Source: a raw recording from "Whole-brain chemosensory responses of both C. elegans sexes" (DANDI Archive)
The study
Adult C. elegans hermaphrodites and males (NeuroPAL strain with GCaMP6s in all neuronal nuclei) are held in the U-shaped trap of a microfluidic chip while food, pheromone, odour, salt, osmotic and toxic cues flow past the nose in random order, each for 15 s followed by 45 s of buffer. It compares chemosensory responses across the brain between the sexes.

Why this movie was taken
It is one of many recordings, not chosen for what it shows, so it may be uneventful. An adult hermaphrodite gets 100 mM NaCl (low salt) from 15.0 to 30.1 s, its first presentation in the recording, with buffer before and after. Left: whole field, head on the left (nose up), tail on the right, mid-body out of view; green is GCaMP6s (brighter means more calcium), magenta a calcium-insensitive red marker of neuronal nuclei. Small specks along the body can be gut autofluorescence. Right: same head enlarged 2x, GCaMP6s alone in gray. 160 frames, about 0.38 s apart, 0 to 59.77 s; 0.4 µm pixels (left panel). Each frame is a maximum projection of 23 smoothed planes, so depth is lost; contrast is fixed, motion and bleaching uncorrected.

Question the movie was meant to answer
Does calcium in any head or tail neuronal nuclei change around the salt pulse, and if so where, when and in which direction?

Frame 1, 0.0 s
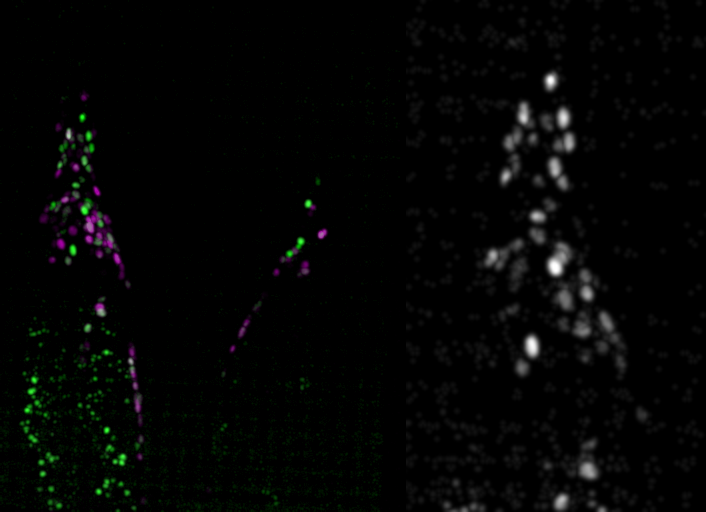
The nervous system of this adult hermaphrodite comprises 302 neurons, and their nuclei fill the head ganglia around the pharynx, continue as a thin ventral nerve cord and gather again in the tail ganglia. Calcium entering an active neuron reaches its nucleus, so nuclear GCaMP6s reports activity with a slight lag and some smoothing.

Chemosensory neurons of the amphid organs send ciliated dendrites to the nose and pass signals through the nerve ring to interneurons and motor neurons. In earlier work, the paired salt sensors divided the task: ASEL responds to rising NaCl and ASER to falling NaCl. The 15 s pulse therefore tests both edges, and whether any response spreads further.

The worm is now in buffer, so this is baseline. Its nuclei already differ widely: several anterior head nuclei, one in the mid-head cluster, one at the rear of the ganglia and a few in the tail are bright, while many marker-positive nuclei carry little GCaMP6s signal. One frame cannot separate high calcium from strong reporter expression or nuclei overlapping in projection, so only changes over time will be informative. The speckles along the mid-body are probably gut granules, not neurons.

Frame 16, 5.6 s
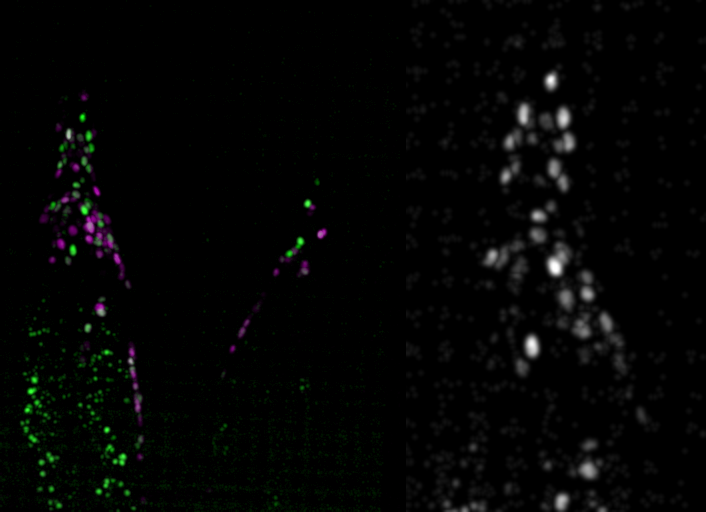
The worm is still in buffer, and no head or tail nucleus shows a calcium change that stands out from frame-to-frame flicker. The bright anterior nuclei, the mid-head nucleus and the one at the rear of the ganglia all hold their signal for 5.6 s, as do the bright tail nuclei. Small differences among the dim ventral and posterior head nuclei come and go without a consistent direction.

This steadiness makes it unlikely that the bright nuclei were caught in the middle of a brief transient, since a decaying GCaMP6s signal would usually fall noticeably over several seconds. Sustained calcium or simply more reporter remains possible, and this interval cannot separate them. A quiet baseline also does not mean silent neurons: many C. elegans neurons signal with graded potentials, and small or fast fluctuations would be blurred in the nucleus. The head and tail barely shift, so later brightness changes can be compared nucleus by nucleus.

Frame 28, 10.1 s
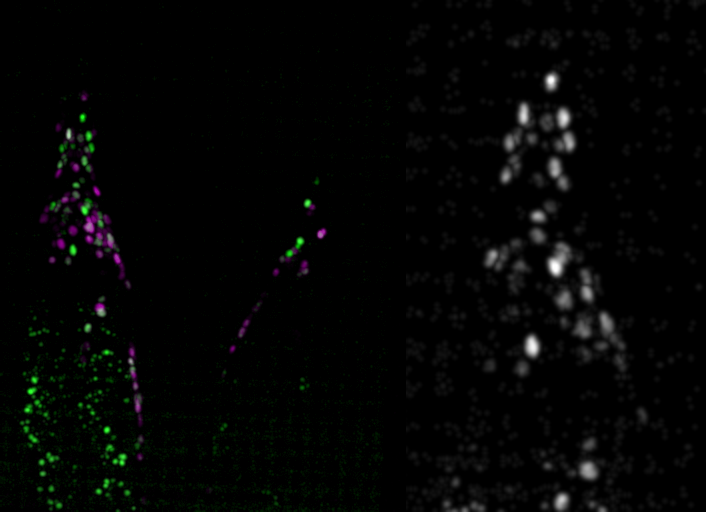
The worm's nervous system stays close to its buffer baseline, with five seconds left before salt arrives. The bright anterior, mid-head, rear head and tail nuclei keep their GCaMP6s signal through 10.1 s. One ventral nucleus near the start of the nerve cord brightens by about 12%, while the calcium-insensitive marker at the same place gains about 30%. Because the marker changes at least as much, this cannot be read simply as a calcium rise; a small local change in depth or overlap would do the same.

Ten steady seconds make lasting calcium elevation or high reporter expression still more likely than a brief transient in the bright nuclei. In other whole-brain recordings, confined worms often switch spontaneously between motor-command states, with groups of interneurons and motor neurons rising or falling together over seconds. No such coordinated switch is visible here, although weak changes in crowded ganglia could be hidden by the projection. Spontaneous changes could still coincide with the pulse by chance, so a response will be most convincing if it is locked to salt onset or removal and if GCaMP6s changes while the marker does not.

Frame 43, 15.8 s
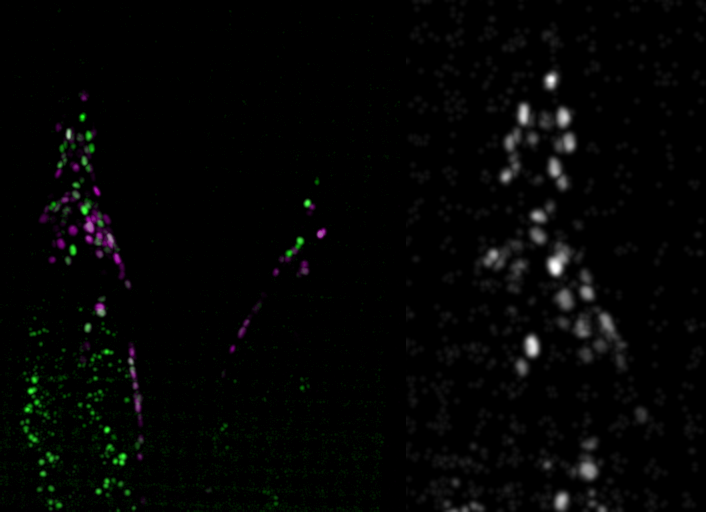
The worm has just crossed from buffer into 100 mM NaCl, and 0.8 s after the valve time no head or tail nucleus shows a clear calcium response. The bright anterior, mid-head, rear head and tail nuclei keep their GCaMP6s signal through the switch.

This is too early to call the neurons unresponsive. The new solution must reach the nose and enter the amphid pore. Earlier work shows that raised NaCl then lets calcium enter ASEL's sensory ending through TAX-2/TAX-4 channels and depolarises the cell (PMC6401061), and calcium must still spread to the nucleus and bind a fairly slow indicator. Together these steps could plausibly take a second or more.

The baseline was not perfectly flat. The ventral nucleus near the start of the nerve cord passed a shallow peak in both channels and has begun to fall back. A large nucleus just in front of the bright rear one, almost without GCaMP6s signal, has gained about a third in its calcium-insensitive marker since the start. The head itself stays in place, so any later change must be judged against this slow drift of the marker.

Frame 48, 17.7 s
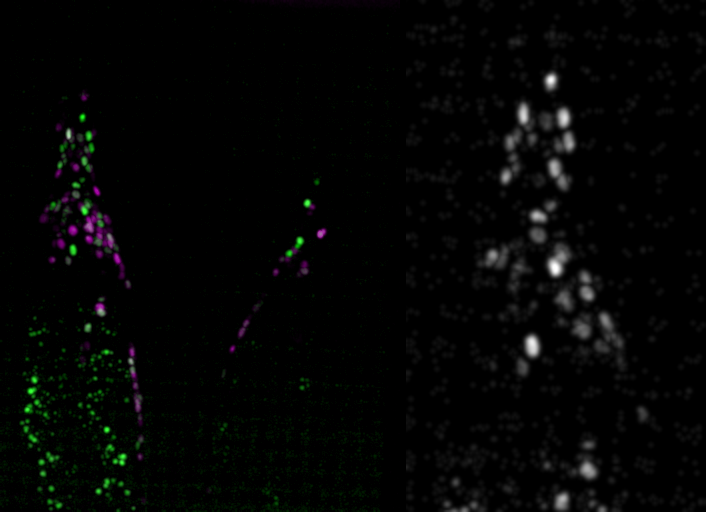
A few head nuclei are beginning to change about 2 to 3 s into the salt, but not yet in a way that reports calcium alone. In the large nucleus just in front of the bright rear one, GCaMP6s first lifts faintly out of the background at 17.7 s. Its calcium-insensitive marker starts to climb at the same time and at the nucleus's rim is already more than half again as strong as just before the pulse. A ventral nucleus with little GCaMP6s also brightens in the marker from about 17 s. Beside it, a dim ventral nucleus with both labels loses about a fifth of its GCaMP6s between 15.8 and 17.7 s, and its marker starts to fall as well.

These changes in both directions would suit cells excited and inhibited by rising NaCl, but a true calcium signal should leave the marker alone. Tissue shifting in depth is one explanation, although the head moves sideways by hardly 0.1 µm. The bright anterior, mid-head, rear head and tail nuclei and the nucleus behind the bright rear one hold their GCaMP6s signal, so no widespread switch in network state accompanies the onset.

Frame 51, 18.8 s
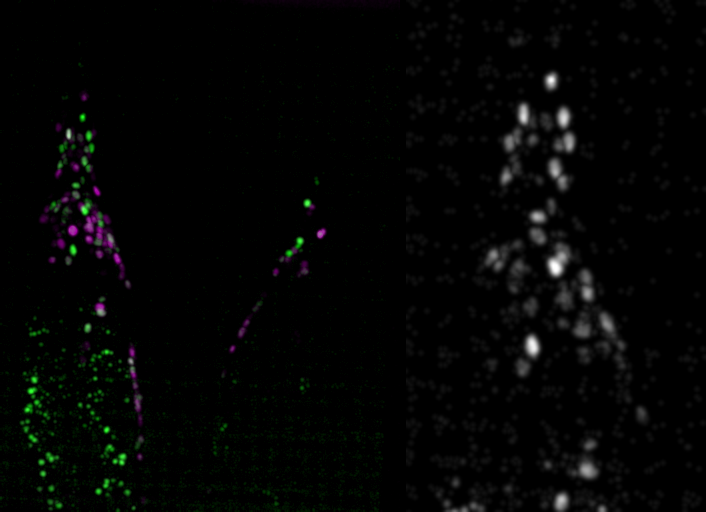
One dim head nucleus, the large one just in front of the bright rear nucleus, is brightening during the salt pulse. Its GCaMP6s signal is barely above background at 17.7 s, firmer by 18.4 s and clear at 18.8 s, almost 4 s after the valve opened. The direction and timing would suit a salt-driven calcium rise, in a sensory neuron or a cell downstream. However, its calcium-insensitive marker climbs in step, to about three times its pre-pulse level at the nuclear rim, so the GCaMP6s rise cannot be taken as calcium alone.

The dim ventral nucleus that had begun to fade goes on doing so: its GCaMP6s is now about a third below its level at salt onset, and its marker is falling too. In the nucleus touching the bright mid-head one and in a ventral neighbour of the fading nucleus, only the marker clearly brightens. A small group of nuclei is thus changing together, some up and one down. The bright anterior, mid-head and tail nuclei hold their GCaMP6s signal, so there is no broad network response.

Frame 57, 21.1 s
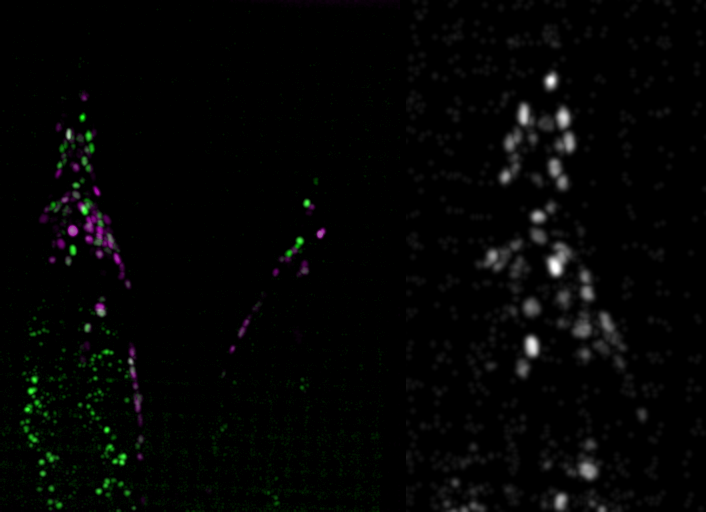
The large nucleus just in front of the bright rear one keeps brightening during the salt pulse. Its GCaMP6s signal more than doubles from 18.8 to 21.1 s, a gradual climb that would fit sustained depolarisation with calcium building up in the nucleus. Its calcium-insensitive marker climbs with almost the same time course, to about 4.5 times its pre-pulse level at the nuclear rim, so a calcium rise in this neuron is possible but not shown.

A shift in depth could raise both signals, yet the nucleus stays in place and many nearby nuclei keep their marker level. The opposite guess is that the signal is real activity leaking into, or carried by, the channel presented as the marker. The movie alone cannot decide.

The change is not confined to one nucleus. The dim ventral nucleus has lost over 40% of its GCaMP6s since salt onset and about a quarter of its marker. The nucleus behind the bright rear one gains about half in marker with no clear change in GCaMP6s. The bright anterior, mid-head, rear head and tail nuclei hold their GCaMP6s signal, so most of the visible nervous system is unaffected.

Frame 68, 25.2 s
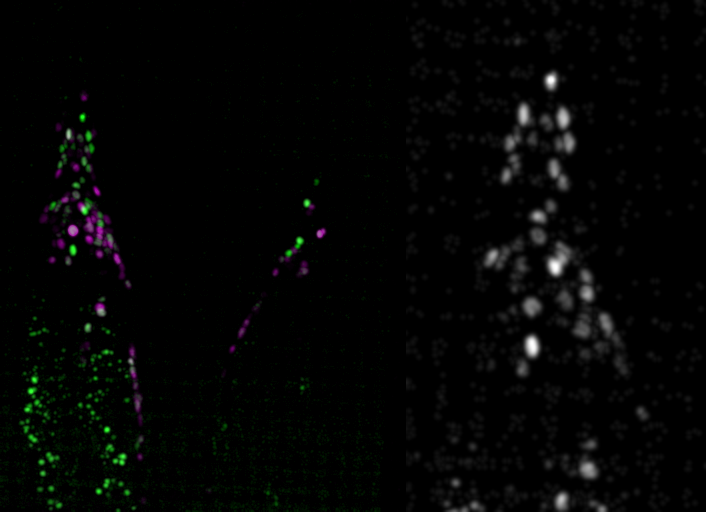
The large head nucleus holds a raised signal while salt stays at the nose. Its GCaMP6s climbs further until about 22.5 s, then levels off at roughly 40% above the 21.1 s level and stays there through 25.2 s. If this is calcium, entry and clearance have come into rough balance. A plateau would suit ASEL, whose membrane in patch recordings stays depolarised for as long as NaCl is applied (PMC6401061), though in another study ASEL calcium rose fast after an upstep and soon decayed to a steady level (PMC6333676). The calcium-insensitive marker in the same nucleus follows the same climb and plateau, so the calcium reading stays unproven.

The dim ventral nucleus remains at little more than half its GCaMP6s level at salt onset, with its marker lowered too. The two other nuclei whose marker had brightened also remain raised. The bright anterior, mid-head, rear head and tail nuclei hold steady in GCaMP6s, so no spread to a wider network is visible. About five seconds of salt remain.

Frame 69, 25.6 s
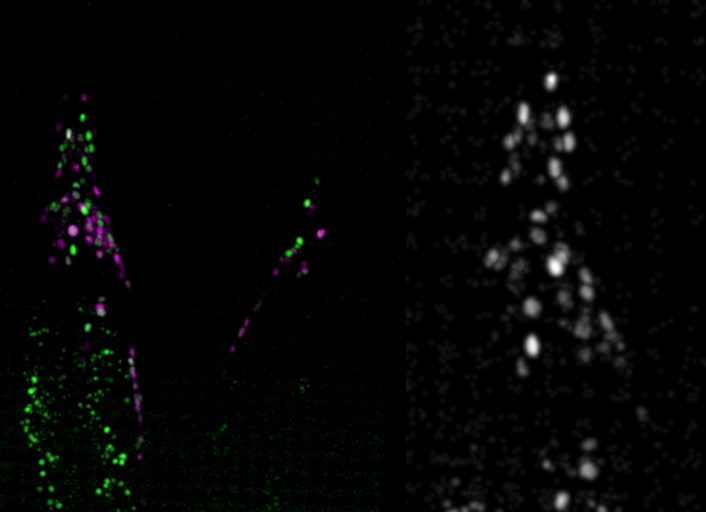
The large head nucleus keeps its raised signal while salt remains on. Just in front of the bright rear nucleus, it has about the same GCaMP6s signal at 25.6 s as at 25.2 s, and its marker is equally strong, so the plateau continues.

The rest of the head shows no new change: the faded ventral nucleus stays low, and the bright anterior, mid-head, rear head and tail nuclei are unchanged. Because nuclear calcium and GCaMP6s usually change over about a second or more, an interval of 0.4 s could reveal only an abrupt event, and none occurred. It cannot separate a salt-driven calcium response from a spontaneous one, or either from whatever is raising the marker; the fall in salt at 30.1 s will test the link to the stimulus.

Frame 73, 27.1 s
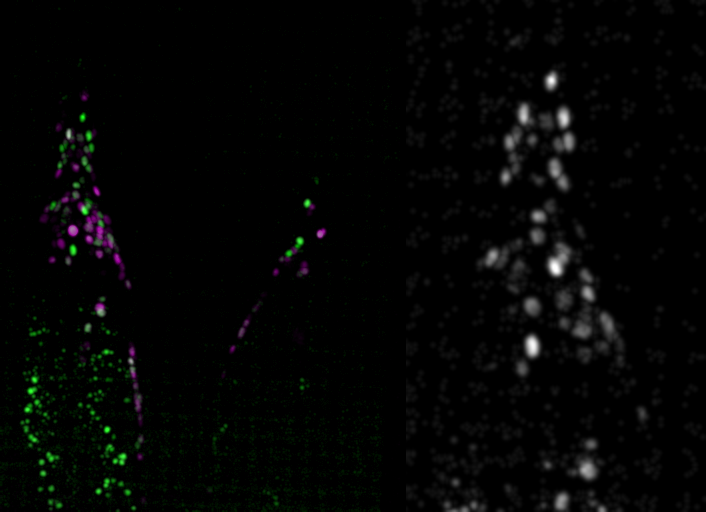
The signal in the large head nucleus slips while salt is still on. Just in front of the bright rear nucleus, GCaMP6s is about 15% lower at 27.1 s than at 25.6 s, though still far above its pre-pulse level. The calcium-insensitive marker at its rim dips by about the same fraction, so the loss cannot be credited to falling calcium.

Salt removal cannot be the cause, with about three seconds of the pulse left. Adaptation of a sensory neuron, or weaker drive to a downstream cell, would lower calcium in this way, but the paired dip in the marker fits equally well with a small change in how much of the nucleus is captured, or with activity affecting both channels.

The dim ventral nucleus keeps fading and is now below half its GCaMP6s level at salt onset, again with its marker. The other bright head nuclei and the brightest tail nuclei hold steady, so no wider network response is visible.

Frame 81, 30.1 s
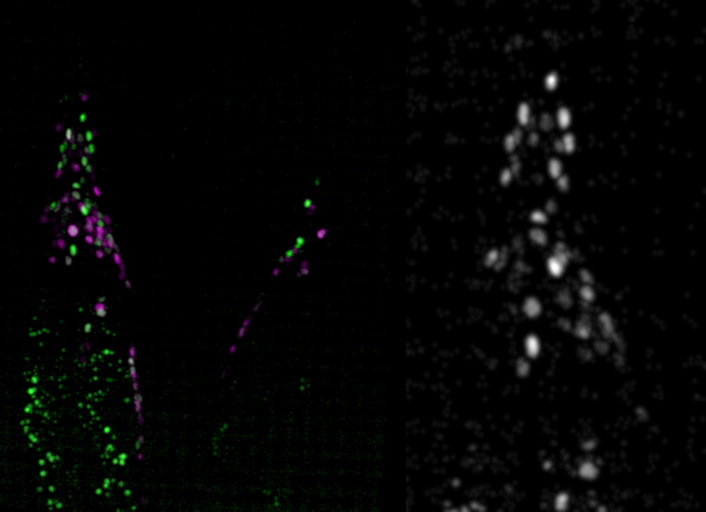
The large head nucleus keeps its raised signal to the end of the salt pulse. Just in front of the bright rear nucleus, GCaMP6s stays low on its plateau until about 28.2 s, then recovers and at 30.1 s is as bright as at 25 s. The dip near 27 s was therefore shallow and brief, not the start of adaptation or run-down. The marker at the nuclear rim recovers with it, so the two signals remain locked together.

The dim ventral nucleus reaches its lowest point, about 45% of its GCaMP6s level at salt onset and about 60% of its displayed marker level. The nucleus touching the bright mid-head one, its counterpart among the ventral nuclei and the nucleus behind the bright rear one still carry extra marker signal. The bright mid-head and tail nuclei hold their GCaMP6s. This small group has stayed changed for some 10 s of salt. The valve is only now switching to buffer, so any response to falling salt could appear only later.

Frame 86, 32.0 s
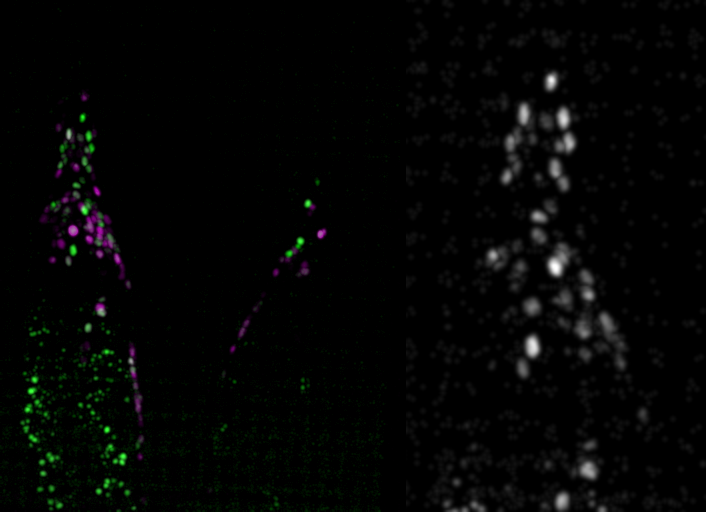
Both groups of altered head nuclei start to reverse as the pulse ends. In the large nucleus just in front of the bright rear one, GCaMP6s slips from about 30.8 s and is about a quarter lower at 32.0 s, though still well above its pre-pulse level. The dim ventral nucleus, which had faded through the salt, turns upward by about 30% from its lowest level. One nucleus that goes down and one that goes up on salt removal is the pattern expected of an ON and an OFF cell, such as ASEL and ASER (PMC8045692).

The calcium-insensitive marker reverses in the same direction in both nuclei, however, so this is not yet evidence of calcium. The timing also needs caution: the large nucleus took 2.5–4 s to brighten after the valve opened, yet fades within about 1 s of closing, perhaps before the nose is fully washed. The bright anterior, mid-head and tail nuclei hold steady.

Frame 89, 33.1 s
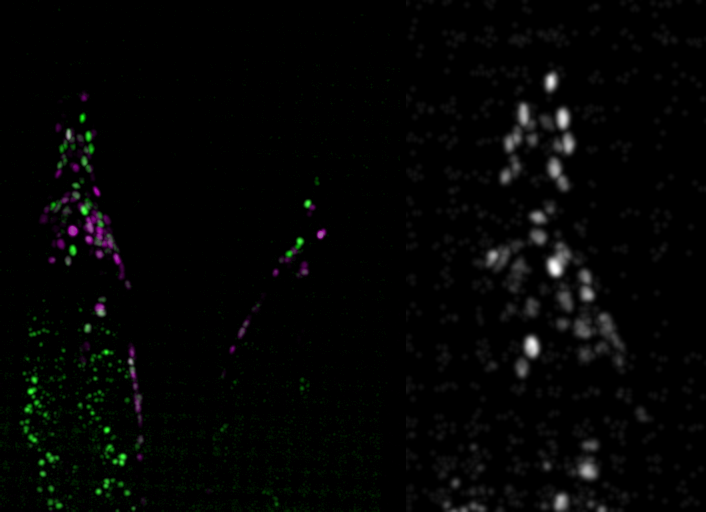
The large head nucleus keeps fading now that the pulse has ended. Just in front of the bright rear nucleus, GCaMP6s falls at each step from 32.0 s and by 33.1 s is down to about a third of its plateau. This exceeds the shallow dip near 27 s, so the decline is real. If calcium is responsible, entry has dropped sharply, with pumps, slow nuclear exchange and GCaMP6s unbinding setting the decay. The marker at the nuclear rim falls at the same time by about 40% from its plateau, so loss of signal from the whole nucleus remains an alternative.

A rise and a fall that both follow the valve link the change to the stimulus more firmly, though one trial cannot exclude coincidence. The dim ventral nucleus goes on recovering in both channels. From about 32.7 s a lateral nucleus brightens in the marker by about half, with no clear change in GCaMP6s. The bright anterior, mid-head and tail nuclei hold steady.

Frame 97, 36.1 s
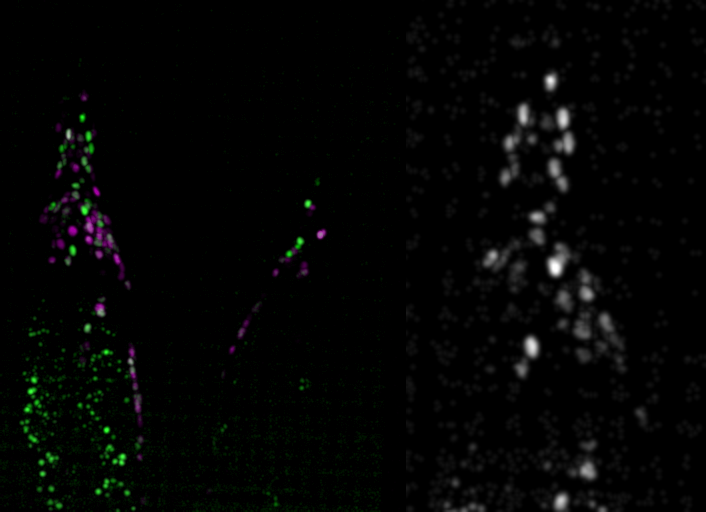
The large head nucleus has lost the GCaMP6s signal it gained during the salt pulse. Just in front of the bright rear nucleus, it fades through 34.2 and 34.6 s and is back near background from about 35 s, as before the pulse. The fall took roughly 4 s, a pace that calcium clearance, nuclear exchange and GCaMP6s unbinding could set. Its calcium-insensitive marker falls too: at the rim it has lost most of its gain, though it is still about 60% above its pre-pulse level at 36.1 s. The lag need not mean separate causes, because a faint GCaMP6s signal drops below the visible floor sooner.

The change was reversible and lasted about as long as the salt. That favours a link with the stimulus over a lasting change in network state, whether it acted through calcium or through the tissue. The dim ventral nucleus has now regained about 80% of its GCaMP6s level at salt onset and nearly all its displayed marker. The bright anterior, mid-head and tail nuclei show no prompt change.

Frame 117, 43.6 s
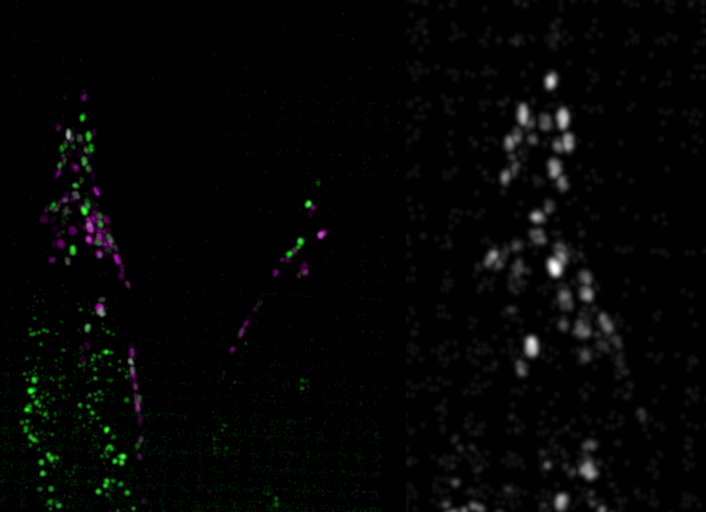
The large head nucleus stays dark in GCaMP6s in buffer. Just in front of the bright rear nucleus, it remains near background from 36.1 to 43.6 s, with no second rise 13.5 s after salt removal. That argues against one peak of a quickly repeating spontaneous rhythm. Its marker meanwhile keeps falling, smoothly, to about two thirds of its pre-pulse level, so a faint GCaMP6s signal could now be missed, and whatever raised the marker has fully reversed and overshot.

The dim ventral nucleus completes most of its recovery, to about 90% of its GCaMP6s level at salt onset, and its marker is back at its displayed maximum. The lateral nucleus that brightened in the marker after removal has begun to fade. The dim nucleus between the two bright anterior ones varies only within flicker. The brightest head and tail nuclei change by no more than a slow decline of the kind bleaching gives, so there is no wider network switch.

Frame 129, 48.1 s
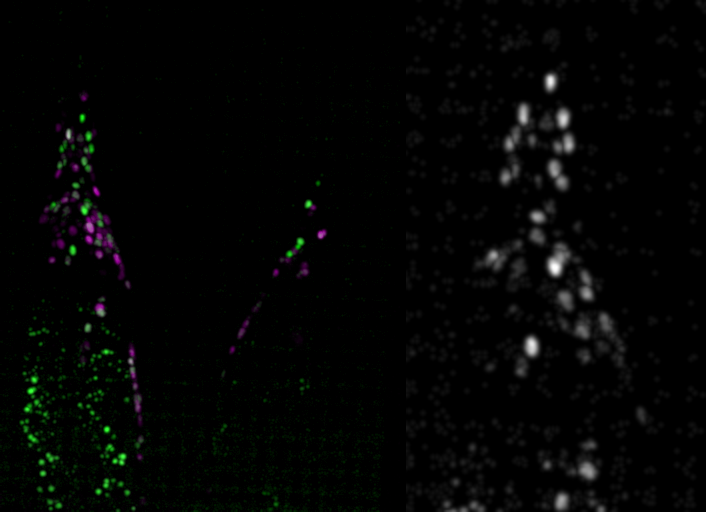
The large head nucleus remains dark in GCaMP6s 18 s after the valve closed: the nucleus just in front of the bright rear one stays near background through 48.1 s. With the quiet period now longer than the raised period itself, a quickly repeating rhythm becomes less likely, although a rare spontaneous event that happened to coincide with salt is still possible. Its marker has slipped to about half its pre-pulse level, so it would show a weak signal less well than before.

The dim ventral nucleus holds its recovered level in both channels, and the marker in the lateral nucleus continues to fade towards its earlier level. The dim nucleus between the bright anterior pair and the one behind the bright rear nucleus vary only within flicker, and the bright mid-head and tail nuclei hold nearly steady. The visible nervous system thus stays near its buffer baseline, with no wider switch in network state.

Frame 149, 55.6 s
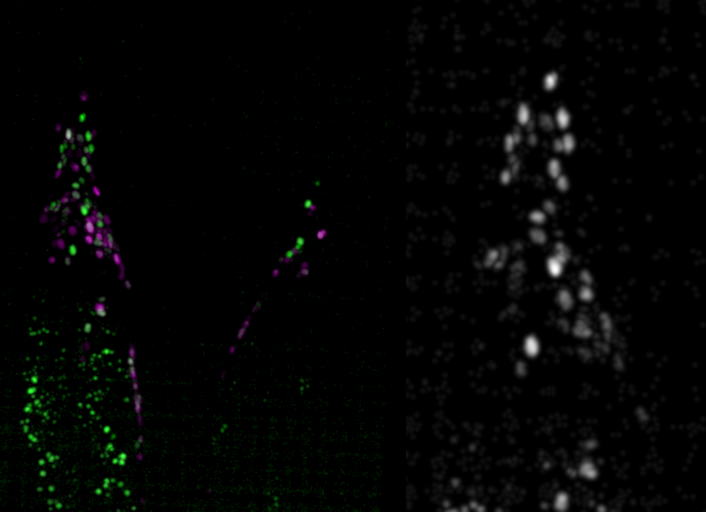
The large head nucleus is still dark in GCaMP6s 25 s after the valve closed: the nucleus just in front of the bright rear one stays near background through 55.6 s. Neither a delayed rebound nor a second rise is visible, and its marker, which had fallen to about half its pre-pulse level, has begun to recover slightly. One salt-linked rise and recovery remains the simplest account of timing, but its cause is open because the marker rose and fell with it, and only repeated pulses could establish the link.

The dim ventral nucleus now matches its GCaMP6s level at salt onset. The dim nucleus between the bright anterior pair and the small one in front of the mid-head cluster change only within flicker. The bright anterior, mid-head, rear head and tail nuclei hold nearly steady, so no coordinated change in network state is visible.

